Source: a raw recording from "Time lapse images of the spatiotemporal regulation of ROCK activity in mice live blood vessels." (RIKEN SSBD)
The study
The authors image subcutaneous arterioles of living mice by two-photon microscopy before and after focal laser ablation, used as a model of vasospasm. Mice express FRET sensors for ROCK, ERK or PKA, or a smooth-muscle calcium sensor; some receive fasudil, hexamethonium, atropine or PBS.

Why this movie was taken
It is one of several ROCK-sensor recordings in the control group. Top: total sensor fluorescence (grey), showing structure, not activity. Bottom: FRET/CFP ratio relative to its baseline median, blue 0.8 through green 1.05 to red 1.3 (higher = more ROCK activity), dimmed where signal is weak, grey where a detector saturated. One optical plane, 134 x 67 µm, 69 frames, 3.32 s apart, 0 to 227 s. Frames 1-20 are baseline; frames 21-29 are black, with no images. Ablation is inferred to fall in this pause; imaging resumes at frame 30 (97 s). The presumed target is 58% across and 62% down the field. The sensor is not specific to smooth muscle. The ratio is uncalibrated, can drift, is unreliable in burned tissue and flowing blood, and can shift with focus; motion is uncorrected. Channel identities are inferred.

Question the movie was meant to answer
Do ROCK sensor ratio and vessel shape differ before and after focal laser ablation, and if so where and when?

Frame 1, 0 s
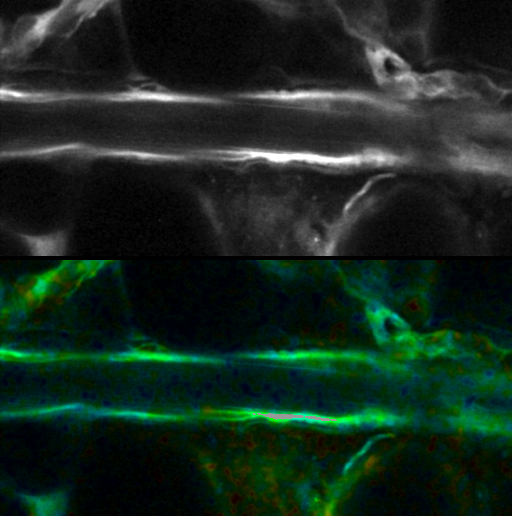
The system is a living subcutaneous arteriole, cut lengthwise by the optical plane so that its wall appears as two bright bands about 14-17 µm apart, flanking a dim, blood-filled lumen about 11-14 µm wide. The wall should contain an endothelial lining wrapped by circumferential smooth muscle. The sensor labels more than muscle, and in sister recordings the brightest band lies inside a row of dimmer rounded outer cells, so these bands are probably largely endothelium. Farther along, the wall blurs across the lumen, probably as the vessel leaves the plane. Large dark rounded spaces outside are probably adipocytes, with connective tissue and perhaps small vessels between them.

In arterioles generally, calcium activates myosin light-chain kinase to start contraction, while RhoA-activated ROCK inhibits myosin phosphatase, keeping myosin phosphorylated and tone sustained (PMC12650322). The experiment asks whether a focal burn, presumably on the lower wall, raises ROCK activity and narrows the vessel, and how far either change spreads.

For now the arteriole is uninjured and open, its two walls nearly parallel with no focal constriction. The sensor ratio lies mostly near its baseline along both walls, with no obvious ROCK hotspot; being normalised, it does not reveal absolute resting activity. The brightest stretch of lower wall, at the presumed target, is partly saturated, so ROCK cannot be read there.

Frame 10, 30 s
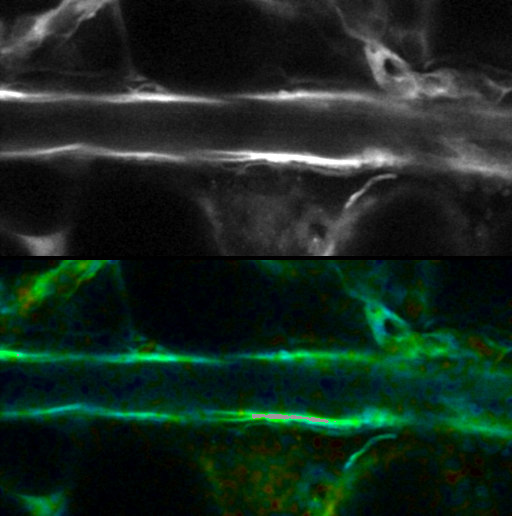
The uninjured arteriole is holding a steady tone while blood moves through it. Over these 30 s its walls stay parallel and its outer width varies by only about 0.3 µm, with no constriction, dilation or visible rhythmic vasomotion. Thin streaks running along the lumen in single frames are probably sensor-bearing blood cells swept past during the scan, a sign of flow though not a measure of its speed. Arterioles in general can cycle their diameter over seconds to tens of seconds, so the smooth muscle here is probably in a near balance between myosin phosphorylation and dephosphorylation, although 30 s is too short to exclude slower cycles.

ROCK activity shows no sustained rise or travelling change along either wall. The ratio stays near baseline, and the patchy fluctuations in the dim tissue below the vessel are no larger than frame-to-frame noise. An inner strand along the upper wall appears and fades within a few seconds, probably as the living tissue shifts through the optical plane, so a brief, local ratio change there would not prove signalling. At the presumed target, the wall remains partly saturated, leaving its ROCK baseline unreadable.

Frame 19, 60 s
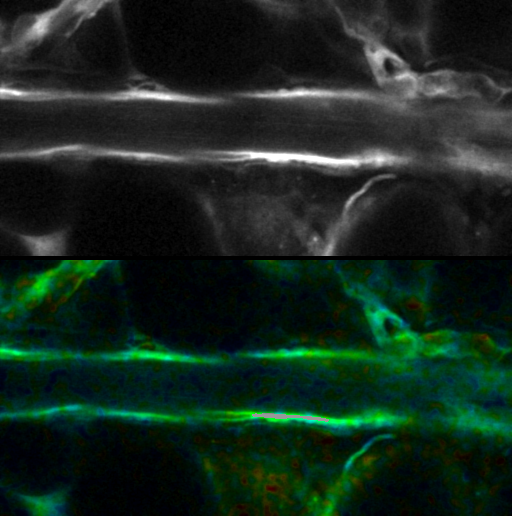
The arteriole is still holding steady tone near the end of baseline. Over a full minute its walls have stayed parallel and its outer width has scattered by only about 0.3 µm, with no narrowing at the presumed target and occasional blood-cell streaks still crossing the lumen. This extends the earlier evidence for balanced myosin phosphorylation and makes vasomotion faster than about a minute unlikely unless it is very small, though slower cycles remain possible.

ROCK activity shows no sustained or spreading rise along either wall, and small ratio differences come and go between neighbouring frames. At 60 s the perivascular cell or small vessel beside the upper wall shows a more rounded neighbouring profile, while a dark pocket in the tissue below is smaller and fainter. Both probably reflect slight tissue movement through the optical plane rather than cell remodelling. The dark centre of the perivascular structure persists; it could be a sensor-excluding nucleus or a small lumen.

The uninjured vessel therefore gives a stable reference for shape, but its ROCK reference has a gap where the target wall remains saturated.

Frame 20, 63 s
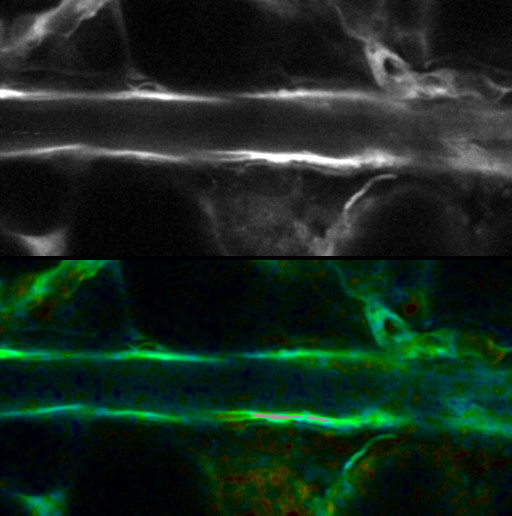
The arteriole reaches its last baseline image with tone unchanged: both walls lie where they were 3 s earlier and the vessel has neither narrowed nor widened beyond its usual scatter. ROCK activity also stays near baseline along the readable walls, with no new hotspot. The saturated stretch at the presumed target waxes and wanes from frame to frame, and most of its core still cannot be read.

What does change is the tissue beside the vessel. The rounded profile next to the upper-wall perivascular cell or small vessel gives way to a looped one, and the strands in the tissue below separate around a dark notch. Cells are unlikely to remodel this much in 3 s while the arteriole keeps its shape, so these structures have probably shifted through the optical plane. Through all of baseline, however, such shifts move the average ratio of the perivascular structures by only about 1%, so this flicker sets a low noise level for judging them after injury.

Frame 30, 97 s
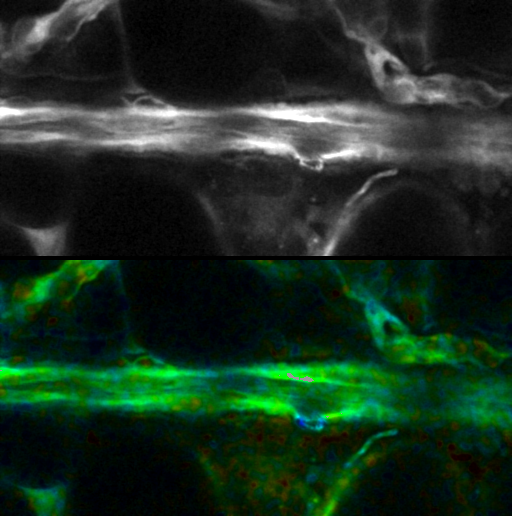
The arteriole has constricted along most of its visible length, not just at the wound. Away from the burn its wall bands sit about 6-7 µm apart instead of 14-16, its outer width has fallen by about a third, and streaked, thick wall material fills most of the lumen. The small loop attached to the upper wall has moved inward with it, while the larger perivascular cell nearby and the tissue below largely keep their profiles, so a focus shift is unlikely to explain the narrowing. The streaks run lengthwise, so they are probably buckled endothelium squeezed by contracting smooth muscle; sister control recordings show similar filling after ablation.

The lower wall is broken into a small ring at the presumed target, supporting ablation during the pause. Its low ratio probably reflects burned sensor, not ROCK inactivation. The adjoining wall is drawn in less, perhaps because damaged muscle cannot contract.

Away from the burn, ROCK activity appears modestly higher, by about 2-5%, along the constricted wall, although wall newly in plane lacks a matched baseline. Calcium-driven contraction spreading between coupled cells or through nerves could explain the reach; the pause hides whether ROCK or narrowing came first.

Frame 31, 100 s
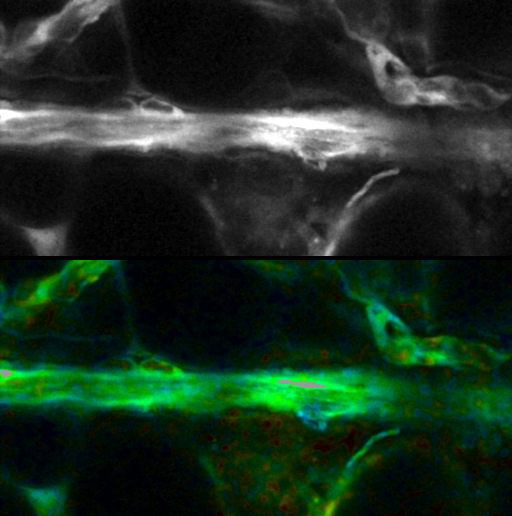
The arteriole keeps tightening around the wound, while the rest of the vessel holds the constriction it had already reached. Beside and beyond the burn the outer wall narrows by a further 2-2.5 µm in this 3 s step; farther away it narrows by only about 0.3-0.4 µm. Smooth muscle bordering the injury is therefore probably still shortening, later than muscle along the rest of the vessel.

Fibrous wall material now covers most of the lumen, and the two wall bands merge at the wound. The outer narrowing is consistent with real squeezing of the lining into folds, although one optical plane cannot prove full closure. The pocket opposite the wound looks mostly covered in this single image, which could also include a small shift of the wall through the plane.

The burn remnant still protrudes but its ring is less distinct, and its sensor ratio stays low, as expected for burned tissue. Elsewhere ROCK activity stays around its 97 s level, with no new hotspot or clear front spreading from the burn. The enlarged saturated patch on the upper wall reflects brighter sensor signal, not ROCK activation.

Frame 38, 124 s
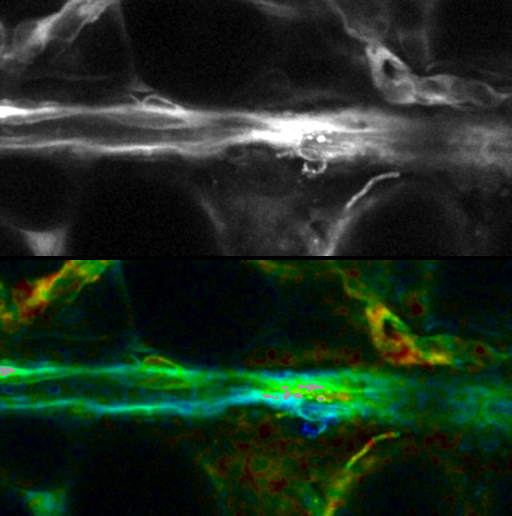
The arteriole holds its constriction until 117 s, then begins to reopen away from the wound. From 120 s a lumen opens first at the far end and extends toward the injury, reaching about 5-6 µm by 124 s. Outer width grows by about 2 µm over the same 7 s, so smooth muscle is relaxing or blood pressure is refilling the vessel. The injured segment stays shut; bright round bodies appear in its pocket at 110 s, probably blebs or fragments of damaged cells.

ROCK activity rises outside the arteriole in sequence. Tissue within about 20 µm of the burn begins rising between 100 and 110 s, the perivascular structure 30-40 µm away jumps by about 10% at 110 s without changing shape, and the one about 75 µm away follows at 117 s. This order suggests a spreading wound signal. After laser injury in other vessels, calcium waves travel by ATP (PMC13738708), and calcium can activate ROCK in fibroblasts (PMC11548655).

The wall's modest rise fades away from the burn as the lumen reopens, so it was brief or partly geometric. The intact-looking lower wall leading to the burn instead falls 5-10% below baseline, perhaps in damaged endothelium. The burn remnant still reads low.

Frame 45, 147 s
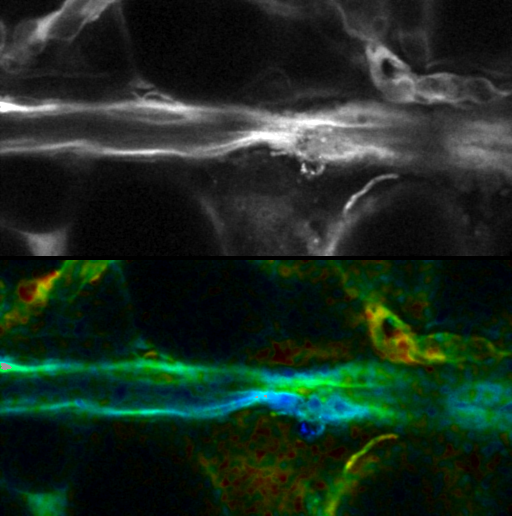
The arteriole is partly reopening away from the wound while the injured segment stays pinched, turning the constriction from diffuse to focal. Where the lumen is clearest it widens to about 7-8 µm, roughly 60-65% of its baseline, as both outer edges move outward and the inner streaks flatten. This steady sequence supports smooth-muscle relaxation with unfolding of the lining. A streak like those of baseline crosses the lumen at 134 s, so blood cells are moving again up to the neck, where the bands are still only about 3-4 µm apart.

Away from the burn, ROCK activity along these walls is back near baseline, giving no sign of sustained elevation. The lower wall leading into the neck keeps falling, to 7-13% below baseline over about 35 µm, while the upper wall opposite does not. Its late, one-sided spread argues against direct burning; an injured endothelial cell losing ROCK activity, or altered pH or sensor in a dying cell, could explain it.

At the wound, the saturated patch and bright bodies fade by 140-147 s, leaving granular material that fills the lower half of the segment. It may be damaged wall or a platelet-rich plug.

Perivascular structures keep their higher ratio, so that response outlasts the wall's.

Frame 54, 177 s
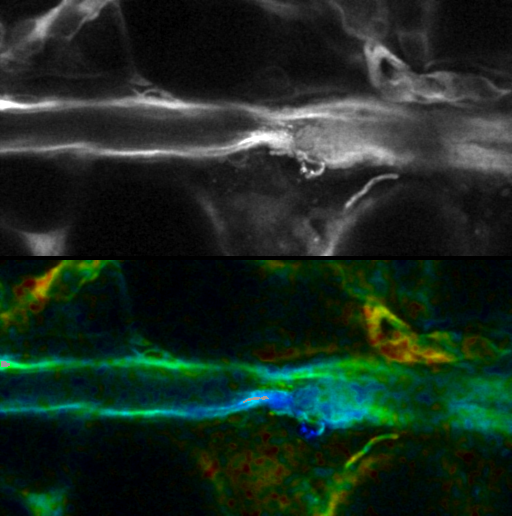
The arteriole keeps reopening on its clear-lumen side, while granular material fills more of the injured segment. Away from the burn, the inner streaks flatten and the open lumen reaches about 8.5-9.5 µm, consistent with slow smooth-muscle relaxation, and streaks from moving blood cells recur at 154-167 s. A neck of thick, bunched wall persists at the wound's edge, though its bands have eased apart to about 6 µm, so constriction is now sharply focal there.

Beyond this neck, the material changes from a rounded, speckled mass at 147-160 s to a finer-grained one that reaches the upper wall by about 174-177 s and extends along the vessel. The segment widens by nearly 3 µm as this happens but stays narrower than before injury, so it is re-expanding rather than bulging. The granular texture, unlike the earlier lengthwise wall streaks, favours a growing platelet-rich plug or packed blood cells, though there is no platelet marker.

The mass reads below baseline, but blood-borne cells would lack a matched reference. The perivascular ratio remains raised. The lower wall leading to the neck falls to about 15% below baseline near the burn, while the wall farther away stays close to baseline.

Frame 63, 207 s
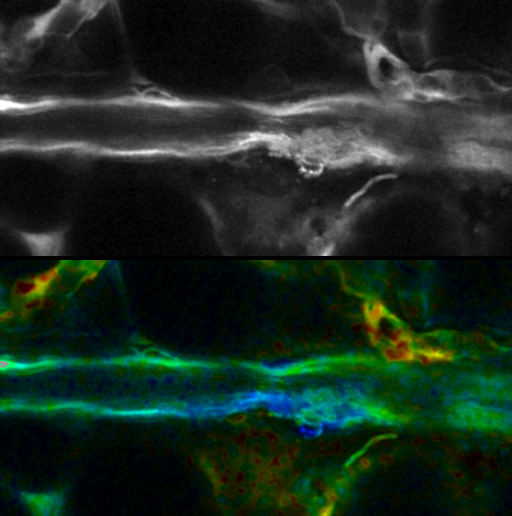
The injured segment is partly clearing: its granular mass pulls away from the upper wall and leaves a narrow channel past the wound. The mass still spans the lumen until about 194 s, then recedes fairly abruptly by 197 s; material hazes the channel once more at 200 s before it stays open at 204-207 s, when a lumpy, compact core remains on the injured lower wall. The dark pocket in the tissue below comes and goes as before, yet moments with a similar pocket show a filled lumen earlier and a channel later, so plane shift alone is a poor explanation. Blood-cell streaks approach the neck throughout, so flow probably washed out loosely packed blood cells or platelets, leaving an adherent platelet-rich core, although plug contraction is also possible and flow speed is not measured.

Away from the wound, reopening slows to a plateau with the vessel still below baseline width, while the neck continues to ease, to about 7 µm between its bands. Perivascular structures keep a high ratio, but the strand nearest the wound, raised earlier, has lost about half of its rise. The lower wall leading to the burn stays well below baseline; elsewhere the readable wall shows at most small, local elevations of a few percent. The burn itself remains uninterpretable.

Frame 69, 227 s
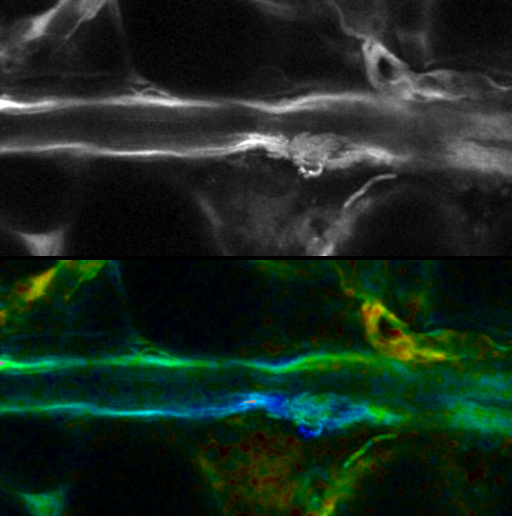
The injured arteriole now carries a small, unstable wall-attached mass with an open channel past it. The mass does not shrink steadily: it rounds up by 217 s, projects to or nearly to the upper wall at 220 s, then loses that projection by 224 s, leaving a channel of about 5-8 µm beside a lower, frayed, lengthwise-drawn edge. The surrounding tissue changes little across that last step, so plane shift alone is unlikely. A platelet-rich thrombus that regains loose material and sheds it into the stream would fit; streaks of moving cells show flow, but platelets are not marked and flow is not measured.

Away from the wound, the clear lumen holds at roughly 8-10 µm, about 70-90% of its baseline, so most of the constriction there has reversed. The neck persists but has widened to about 9 µm between its bands, some 60% of baseline. The readable wall shows no broad ROCK rise despite this residual narrowing, and the lower wall leading to the burn reads 10-16% low over about 30 µm. Perivascular ratios remain above baseline but have eased, slightly in the structure facing the wound and more in the far structure and the near strand. ROCK in the burned wall stays unreadable, so its role in the persistent focal constriction cannot be judged here.

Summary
An arteriole sets its diameter through smooth-muscle tone: calcium starts contraction, and in other work ROCK sustains it by inhibiting myosin phosphatase (PMC12650322). From 0 to 63 s this vessel held steady tone, with wall bands about 15 µm apart, moving blood cells in the lumen and a near-baseline sensor ratio. After the pause, at 97-100 s, the lower wall was broken and the vessel was constricted along most of its visible length, its outer width down by about a third, with further tightening around the wound. The constriction held until 117 s. From 120 s a lumen reopened away from the wound, widening to roughly 8-10 µm (about 70-90% of baseline), while a neck at the wound's edge eased only slowly. Granular material filled the injured segment by 177 s, receded abruptly near 197 s, and remained as an unstable wall-attached mass, probably a platelet-rich thrombus. The wall's modest early ratio rise largely faded as the lumen reopened. Perivascular tissue instead showed a higher ratio, beginning near the wound at 100-110 s and reaching a structure about 75 µm away at 117 s; it eased but persisted to 227 s.

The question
The movie answers partly. Vessel shape clearly differs: compare 63 s with 97-100 s for widespread constriction, and with 177-227 s for reopening beside a persistent neck. The ROCK ratio also differs, most strongly outside the arteriole, where perivascular structures jump by about 10-17% between 107 and 120 s. Wall ratio looked 2-5% higher at 97-117 s, partly perhaps because new wall entered the plane, then returned near baseline away from the burn. The lower wall leading to the burn fell progressively to 10-16% below baseline. The burn's own low ratio is unreadable. The pause hides onset and order, the target was saturated at baseline, the bright bands are probably largely endothelium rather than muscle, and one vessel without ROCK inhibition cannot show that ROCK caused constriction.

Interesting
1. The perivascular ratio rises in order of distance from the wound, about 7 s later at 75 µm than at 30-40 µm, in structures that keep their shape. A similar rise occurs in a PBS sister recording, with smaller, slower ones in two controls. A diffusing or relayed signal such as ATP could activate ROCK in pericytes, endothelium or fibroblasts. I am fairly sure of the rise and moderately sure of its order, but unsure of its cause. Cell-type-specific and phosphorylation-dead sensors, receptor blockers and off-vessel burns would test it.

2. The ratio falls along one wall only, spreading roughly 35 µm from the burn over about a minute, toward the neck that stays narrowest. A PBS sister vessel shows a similar one-sided fall. An injured, elongated endothelial cell may lose ROCK activity, or its pH or sensor may change as it dies. I am fairly sure of the asymmetry, not of the mechanism. A dead sensor, a pH or viability dye, calcium imaging and z-stacks would help.

3. The granular mass clears abruptly and later rounds up, projects and frays. This suggests a thrombus with a stable core and a loose shell. I am moderately confident; labelled platelets, fibrin and plasma, with an antiplatelet drug, would test it.

